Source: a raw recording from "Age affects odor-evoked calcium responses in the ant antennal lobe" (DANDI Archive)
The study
The authors image calcium in the antennal lobe of living clonal raider ants (Ooceraea biroi) given general odorants, alarm pheromones or paraffin oil solvent, to ask whether odour coding differs between ants about two weeks old (nurse-like) and two months old (forager-like).

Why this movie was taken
It is one of many recordings across ages, odours and two concentrations (3% and 48%), not chosen for what it shows. A 61-day-old worker (clonal line B; ie1-DsRed, ObirOrco-QF2, 15xQUAS-GCaMP6s) is given 3% 4-methyl-3-heptanol, an alarm pheromone, triggered from 2.4 to 7.4 s. GCaMP6s reports calcium in Orco-positive olfactory sensory axons in the glomeruli. Right antennal lobe; up is lateral, right is anterior, though the picture may be rotated or mirrored. Top row: mean of 4 planes 25-70 µm deep; bottom row: mean of 4 planes 85-130 µm deep. Left: fluorescence, contrast set separately for each row. Right: dF/F against the first 3 volumes (dark grey none, brighter a rise, black a fall). 40 volumes, 1.21 s apart, 0-47.18 s; 0.385 µm per pixel. Only 8 of 33 planes are used, so some glomeruli are missed. Planes are aligned in x and y; depth motion and bleaching are uncorrected and can mimic changes.

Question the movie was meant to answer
Does calcium in the antennal lobe change around the odour, and if so where, when and for how long?

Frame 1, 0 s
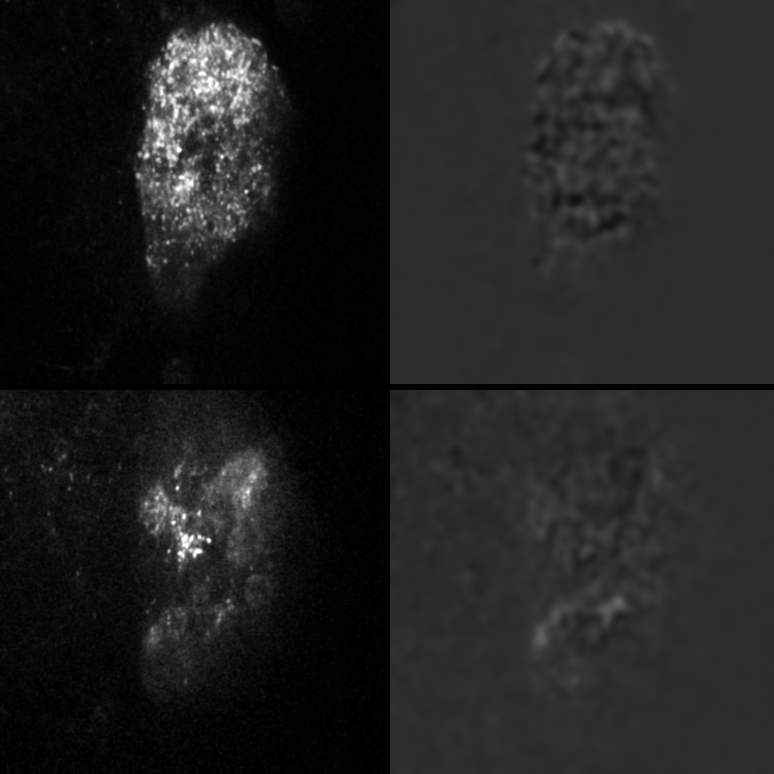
The antennal lobe is the ant's first olfactory relay, and here it is waiting for an odour. Olfactory sensory neurons in the antenna send axons into it, and in insects generally, neurons sharing a receptor converge on the same glomerulus, where they synapse onto projection neurons and local interneurons. Clonal raider ants have about 500 glomeruli. Odorant opens receptor–Orco channels, spikes travel to the axon terminals, and calcium enters there; GCaMP6s reports that presynaptic calcium, not the projection neurons' output. The alarm pheromone, due at 2.4 s, tests which of this old, forager-like worker's glomeruli are tuned to it.

At rest, GCaMP6s already outlines the sensory innervation: dense, speckled terminals fill the superficial lobe, while the deeper planes show patchier innervation, with a bright central cluster and fainter, rounded glomerular territories around it. Resting brightness mixes indicator amount with calcium, so it does not rank activity. The superficial dF/F is fine-grained mottle with no glomerulus standing out. Deeper, a thin band along the edge of the medial territory sits slightly above its baseline; before any odour, this is either spontaneous activity or, more probably given its edge-like shape, a small tissue movement in depth.

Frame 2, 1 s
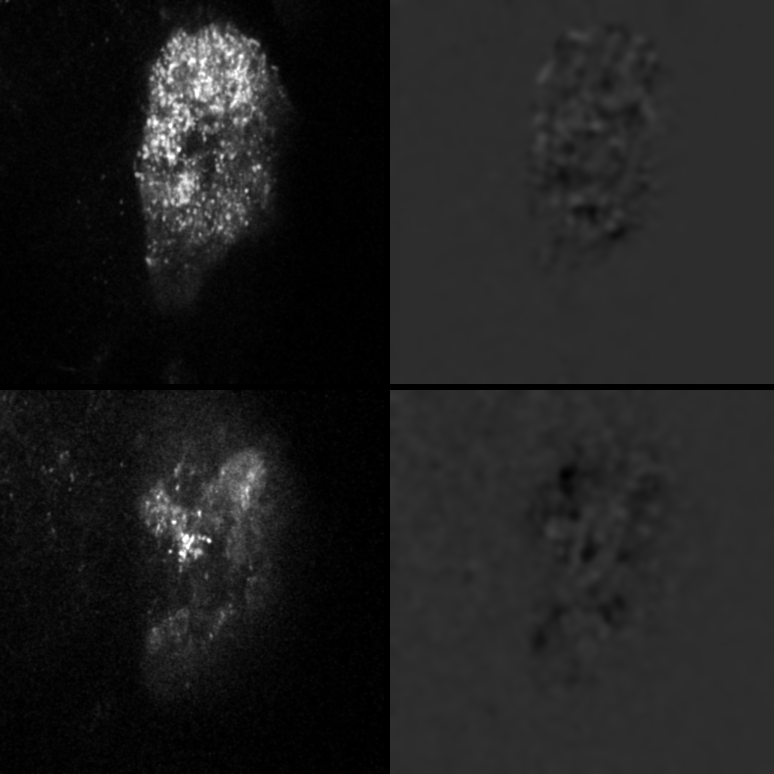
The sensory axons are still unstimulated, since the pheromone is more than a second away, and no glomerulus gains calcium as a whole. The deep medial band has gone from slightly above baseline to slightly below it along the same edge. That dip does not mean the terminals were inhibited: the baseline averages the first three volumes, so a high value at 0 s pushes the later ones down, whether the cause was a brief spontaneous calcium rise or movement.

Movement remains the likelier cause. Small falls now also appear in the lateral and central deep innervation, some beside faint rises, as expected if speckled axon bundles slip slightly through the imaged planes, probably as the living ant's brain shifts. The superficial terminals show only a changed fine mottle. These fluctuations set the noise floor: a convincing odour response should fill a rounded glomerulus, exceed them and persist over several volumes.

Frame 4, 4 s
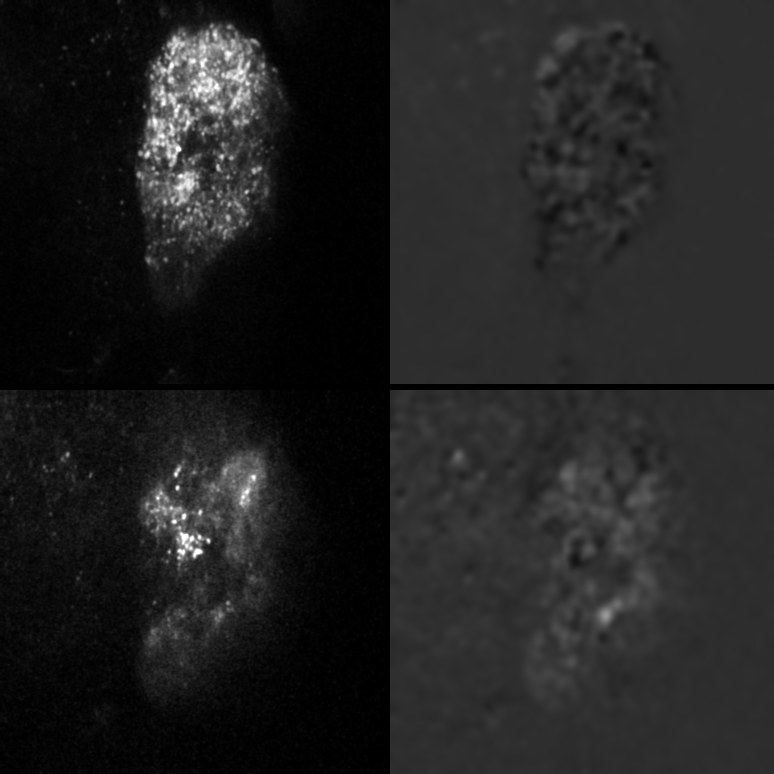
The pheromone valve has been triggered for about 1.2 s, and the deep sensory innervation now reads above baseline, but this is not yet a clear odour response. At the trigger the deep planes still held mixed small rises and falls. One volume later, a weak, diffuse rise covers the lateral, anterior and medial territories, with a small, stronger focus at the anterior edge of the medial territory.

Calcium entering odour-driven terminals could produce this timing. However, pheromone-tuned axons should load particular glomeruli, whereas this rise is broad. The superficial innervation meanwhile shows mostly speckled falls, the central deep cluster has a rise beside a fall, and a spot outside the lobe brightens too. Together these fit the brain shifting in depth. The focus lies near the edge that fluctuated before the odour, so it remains only a candidate; a sustained rise filling a glomerulus would favour real calcium entry.

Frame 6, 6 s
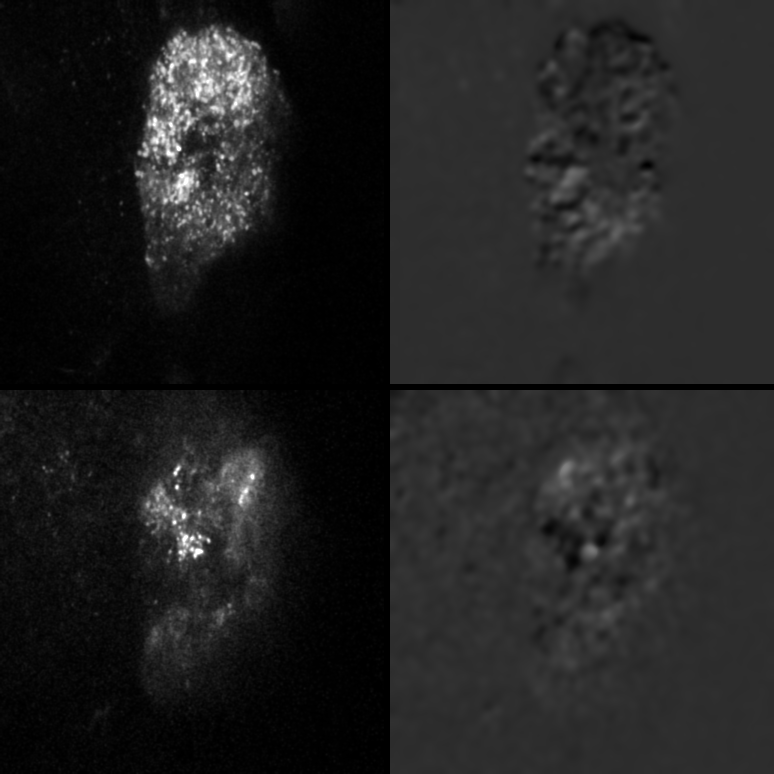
The sensory axons still show no settled odour response, though the pheromone valve has been open for about 3.6 s. The deep medial focus stretched into a band along its edge, then sank into the mottle by 6 s. Steady odour-driven calcium entry should have lasted longer, although terminals that adapt quickly could give a brief transient. The spot outside the lobe faded over the same volumes, so a shared shift in depth is the likelier cause.

The superficial terminals now reverse: the medial part goes from falls to streaky rises in one volume, while the lateral rim stays below baseline. Opposite changes at the two ends suggest the lobe tilting or stretching. One patch over a dense posterior-central terminal cluster rises more compactly and is a new candidate. Deeper, a lateral-posterior rise faded and returned, beside a growing fall in the central cluster. Earlier imaging in this species found alarm pheromones activating few glomeruli, so a true response could be small, or missed between planes.

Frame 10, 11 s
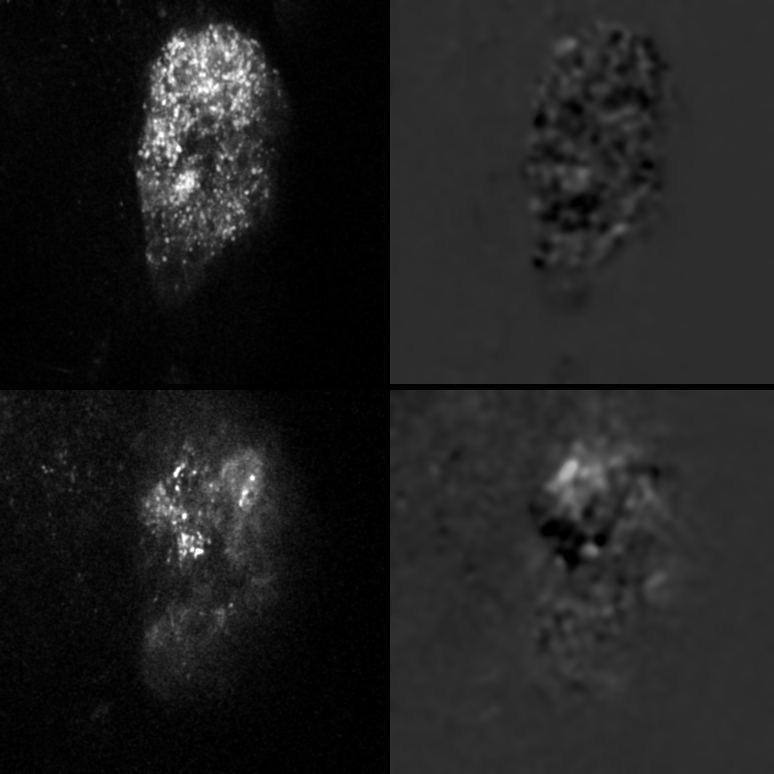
The sensory axons of one deep anterior-medial glomerulus are probably starting to answer the pheromone. Their territory was near baseline at 7 s, then rises about 28% at 8 s, roughly 6 s after the trigger and 1 s after the valve closed at 7.4 s, and holds near 32–35% at 10 and 11 s while the tissue around it gains under 10%. A compact rise in one glomerulus that stays in place is what converging, pheromone-tuned axons should give. Odour travel to the antenna could explain the lag: in another 61-day-old ant given this pheromone, a glomerulus in a similar place also lights up at 8 s.

Movement still explains much of the rest. The stronger lateral-posterior patch was already rising at 6–7 s, weakens at 8 s and climbs again at 10–11 s, so it does not follow the pulse simply. The superficial medial innervation brightens as the patch weakens and is mostly falling when it peaks. The neighbouring central cluster falls further, probably as its terminals leave the imaged planes rather than because they are inhibited.

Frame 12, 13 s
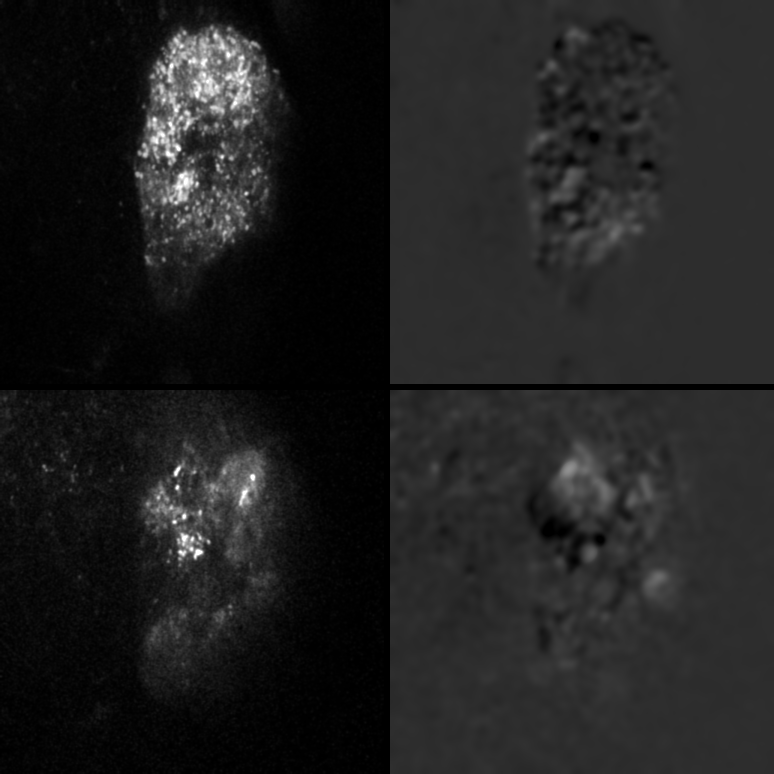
The anterior-medial glomerulus's sensory axons are loading with more calcium. The rise in their territory held near 30% at 11 and 12 s, then reaches about 60% at 13 s and fills a compact, rounded patch about 8 µm across, while the surrounding tissue gains under 10%. This is therefore a second step in a rise that began at 8 s, not a new event. GCaMP6s summing continued spikes from axons still exposed to lingering pheromone would build like this; a glomerulus slipping further into the imaged planes could add to it. In another trial on this same ant, the pheromone also raises this glomerulus from 8 s, whereas 3% ethanol gives it no sustained rise, so pheromone-driven calcium entry is now the better explanation.

Movement continues around it. In the same volume the superficial medial falls shrink, the anterior-medial edge brightens, and the deep lateral-posterior patch loses its brightest streak and spreads into a wider, weaker rise. That patch's change of shape, beside the persisting fall in the central cluster, fits a shift better than calcium clearing.

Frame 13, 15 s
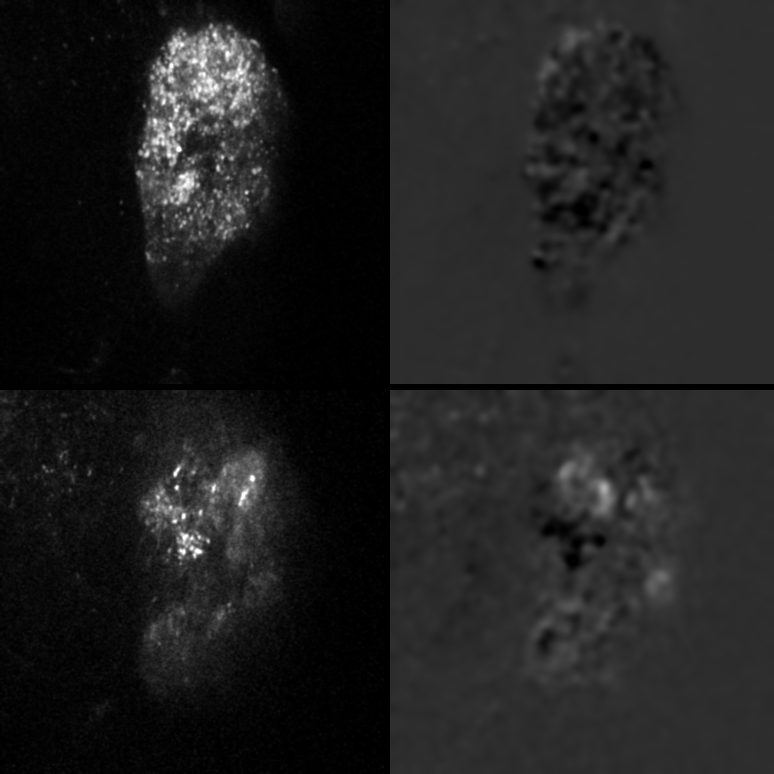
The anterior-medial glomerulus keeps its calcium: its deep terminals stay about 65% above baseline one volume later, in the same place, with the surrounding tissue up only about 12%. The patch is less evenly rounded, probably because the tissue shifted slightly, but it has not dimmed. A one-volume flicker from movement would be less likely to hold its level, so the case for a slow response to the pheromone grows.

The lateral-posterior patch also persists and now looks like a broken ring, strongest on its anterior side. In honeybees and many other insects with large glomeruli, sensory axons end mainly in the glomerular rim, so a ring could be one glomerulus's active terminals; a glomerulus slightly displaced in depth could also brighten at its edges.

Movement again spans both depths. The superficial medial innervation swings from mixed rises to deep falls, while the deep medial territory gains a speckled rise around a small fall, and faint rises appear outside the lobe. Such broad, opposite changes are unlikely to be glomerular tuning.

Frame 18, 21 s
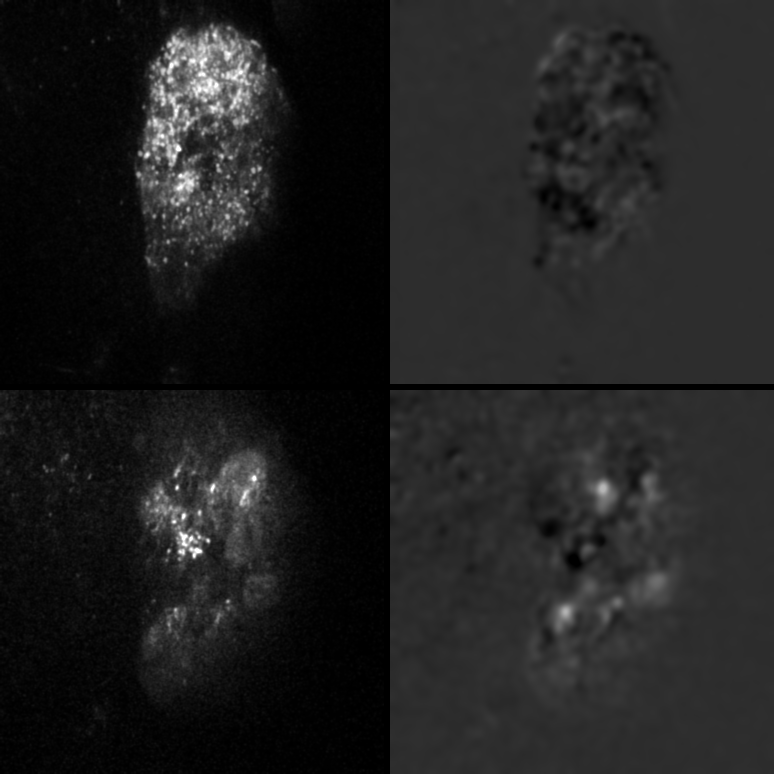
The anterior-medial glomerulus's sensory axons reach their strongest calcium signal, a rise of about 70% at 19 and 21 s, 12–13 s after the valve closed. They dipped to about 40% at 16 s but never returned to baseline. A faint outline of this glomerulus was visible before the odour, and it now stands out because its own terminals are brighter; raw GCaMP6s fluorescence carries the calcium signal, so a clearer outline does not by itself mean displacement. Lingering pheromone, prolonged firing or slow calcium removal could sustain it, with better alignment adding some: the surrounding tissue also gains 16–18% at 19–21 s.

The lateral-posterior patch behaves differently. It brightens and partly fills at 16 s, then fades until only its anterior spot remains by 21 s, while the fall over the neighbouring central cluster, strongest at 16–17 s, shrinks alongside it and the superficial falls ease after 18 s. That looks like the lobe returning toward its starting depth. A new focus on the lateral side of the medial territory at 19 s, where bright axon puncta become visible, is probably innervation moving into the imaged planes.

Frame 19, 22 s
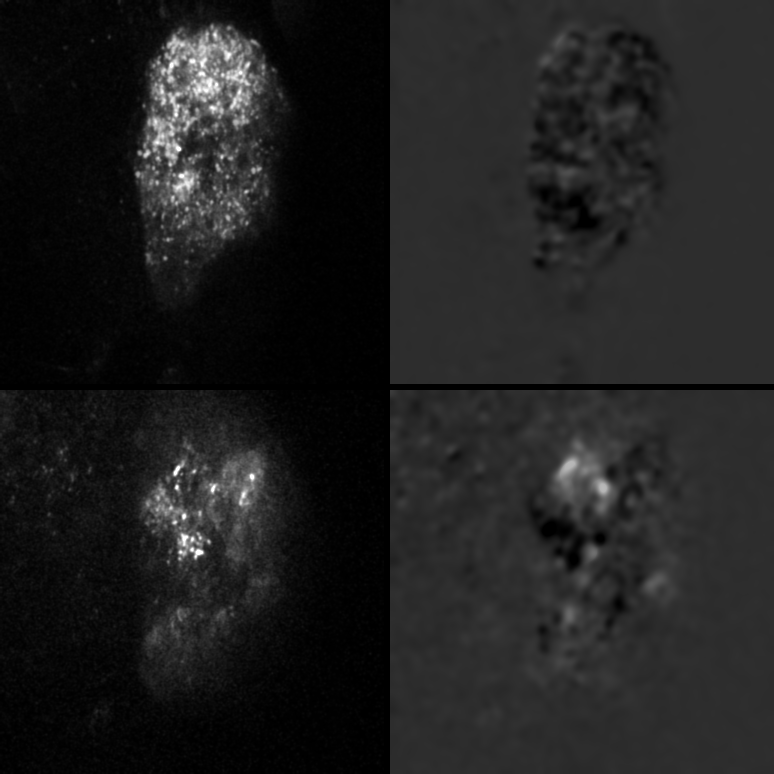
The lobe has probably shifted in depth again, carrying different sensory axons into the imaged planes. Within one volume, almost 15 s after the valve closed, the deep lateral-posterior patch, which had shrunk to its anterior spot, regains a wide rise with a second streak on its posterior side, where elongated bright axon puncta now show in the raw fluorescence. The neighbouring central fall deepens at the same time, as do the superficial medial falls. This combination resembles the state at 15–17 s, so the lobe seems to move back and forth. A spontaneous burst in the lateral-posterior axons remains possible, but would not explain the coordinated changes elsewhere.

The anterior-medial glomerulus dims from nearly 70% to about 44% above baseline. The tissue around it loses about as much of its own smaller rise relative to baseline, so part of that drop is probably the same shift. Its terminals nevertheless remain well above their surroundings, now near baseline, so the slow calcium signal outlasts a change of alignment that alters most of the lobe.

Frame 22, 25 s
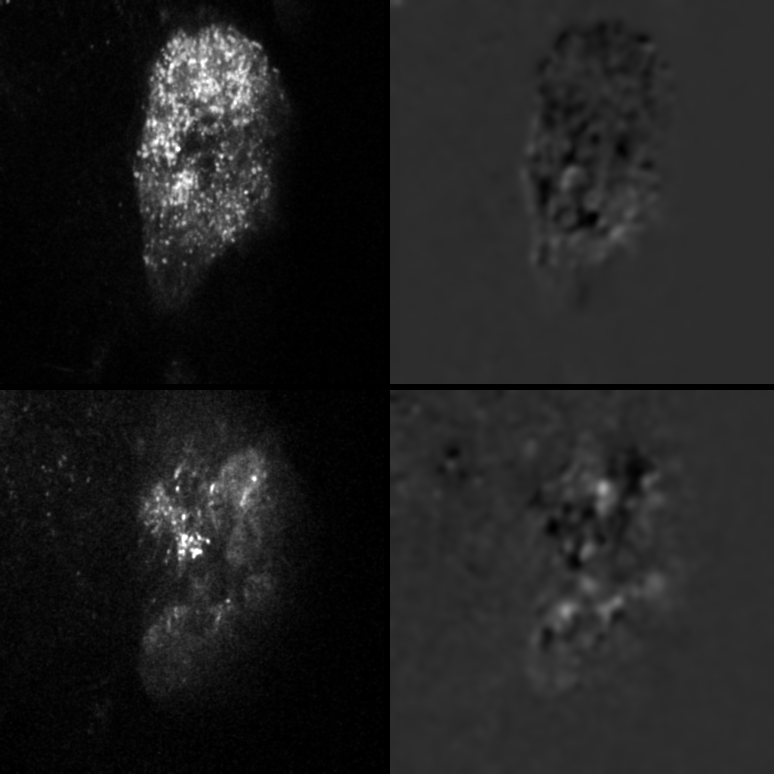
The anterior-medial glomerulus still holds calcium while the lobe moves around it. Its terminals are about 50–60% above baseline at 23 and 24 s, when the rise regains a rounded shape, and about 40% at 25 s, 18 s after the valve closed. Such persistence, in one place and through different alignments, fits lingering pheromone or prolonged axon firing better than a glomerulus slipping in and out of view.

The lobe itself has probably moved again. The deep lateral-posterior rise mostly collapses by 23 s, leaving a faint ring and its anterior spot; by 25 s only the spot stands out. GCaMP6s could dim this fast as calcium clears, but the neighbouring central fall eases too, and the superficial falls, still strong at 23 s, shrink by 25 s, when faint rises edge the medial-anterior border. At 25 s the anterior-medial rise merges with a beaded band along the lateral side of the medial territory, where a row of axon puncta shows. That band, flanked by small falls, is probably innervation entering the imaged planes and is poor evidence of odour tuning.

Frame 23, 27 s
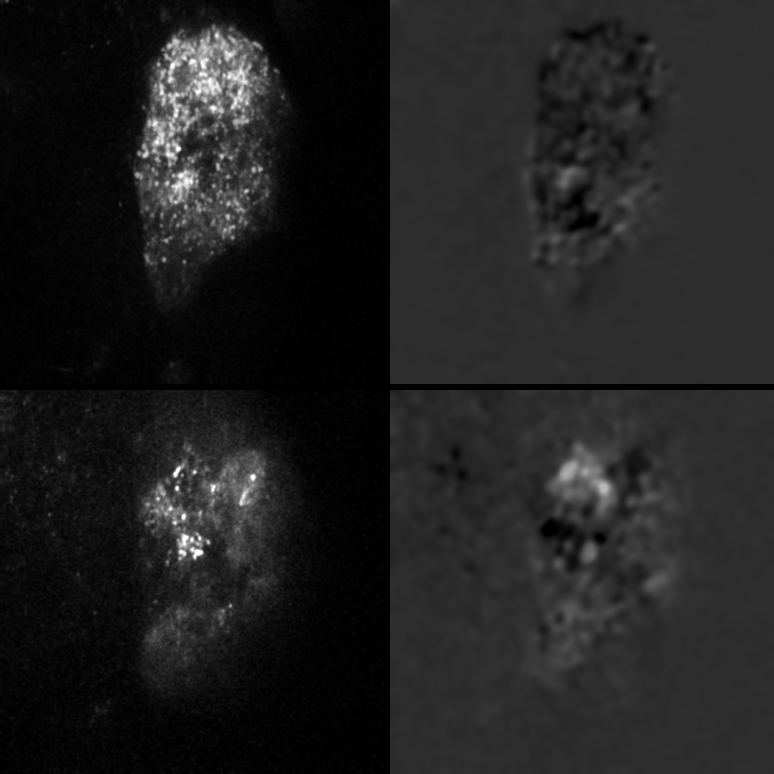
The lobe has probably swung back to the displaced position inferred at 22 s, bringing the same deep sensory axons into the imaged planes. Within one volume, about 19 s after the valve closed, the lateral-posterior rise grows from its single anterior spot to fill a broad patch, and elongated bright axon puncta reappear there in the raw fluorescence. The neighbouring central cluster falls more deeply and the superficial lateral falls strengthen, while the medial band breaks into a weak, diffuse rise as its row of puncta dims.

The patch was also strong at about 11, 16 and 22 s, so it seems to return every 5–6 s. That hints at rhythmic tissue movement, perhaps from muscle contraction or haemolymph pumping, possibly sampled too slowly to show its true rate. Repeated spontaneous bursts in these axons could brighten the patch, but would not change the medial and superficial innervation in step. One odour pulse does not readily explain this recurrence. The anterior-medial glomerulus does not share it: its terminals stay about half above baseline through this swing, as expected of slow calcium rather than alignment alone.

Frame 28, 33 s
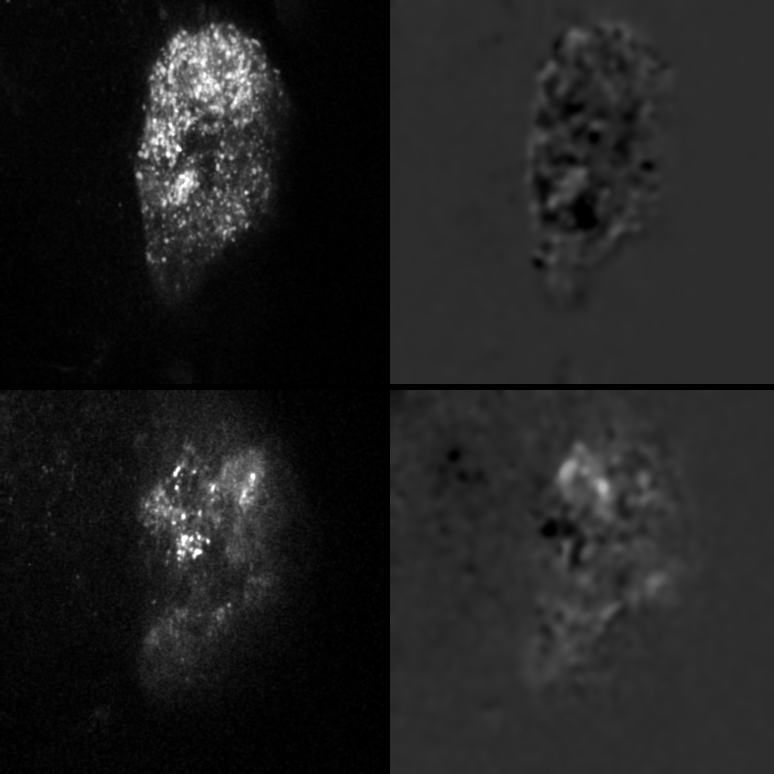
The lobe's movement now looks irregular, while the anterior-medial glomerulus keeps its raised calcium. The deep lateral-posterior rise stays strong at 28 s, dims to a partial ring at 29 s, rebounds at 30 s, then eases into two bright spots joined by a weaker rim by 33 s. That rebound after about 2.4 s does not fit the 5–6 s rhythm I suggested at 27 s. The neighbouring central fall rearranges at 29 s and deepens again at 30 s, as expected if bright axon bundles move out of and back into register.

The anterior-medial terminals never lose their rise: it is about 45% at 28 and 29 s, 33% at 30 s and 55% at 33 s, 25 s after the valve closed. The lower value comes when the patch is strongest, so tilting probably modulates the signal without accounting for all of it. The medial territory gains a ring for one volume at 28 s, probably another alignment effect. The patch no longer returns to baseline, perhaps reflecting slow drift, and remains weak evidence for a pheromone response.

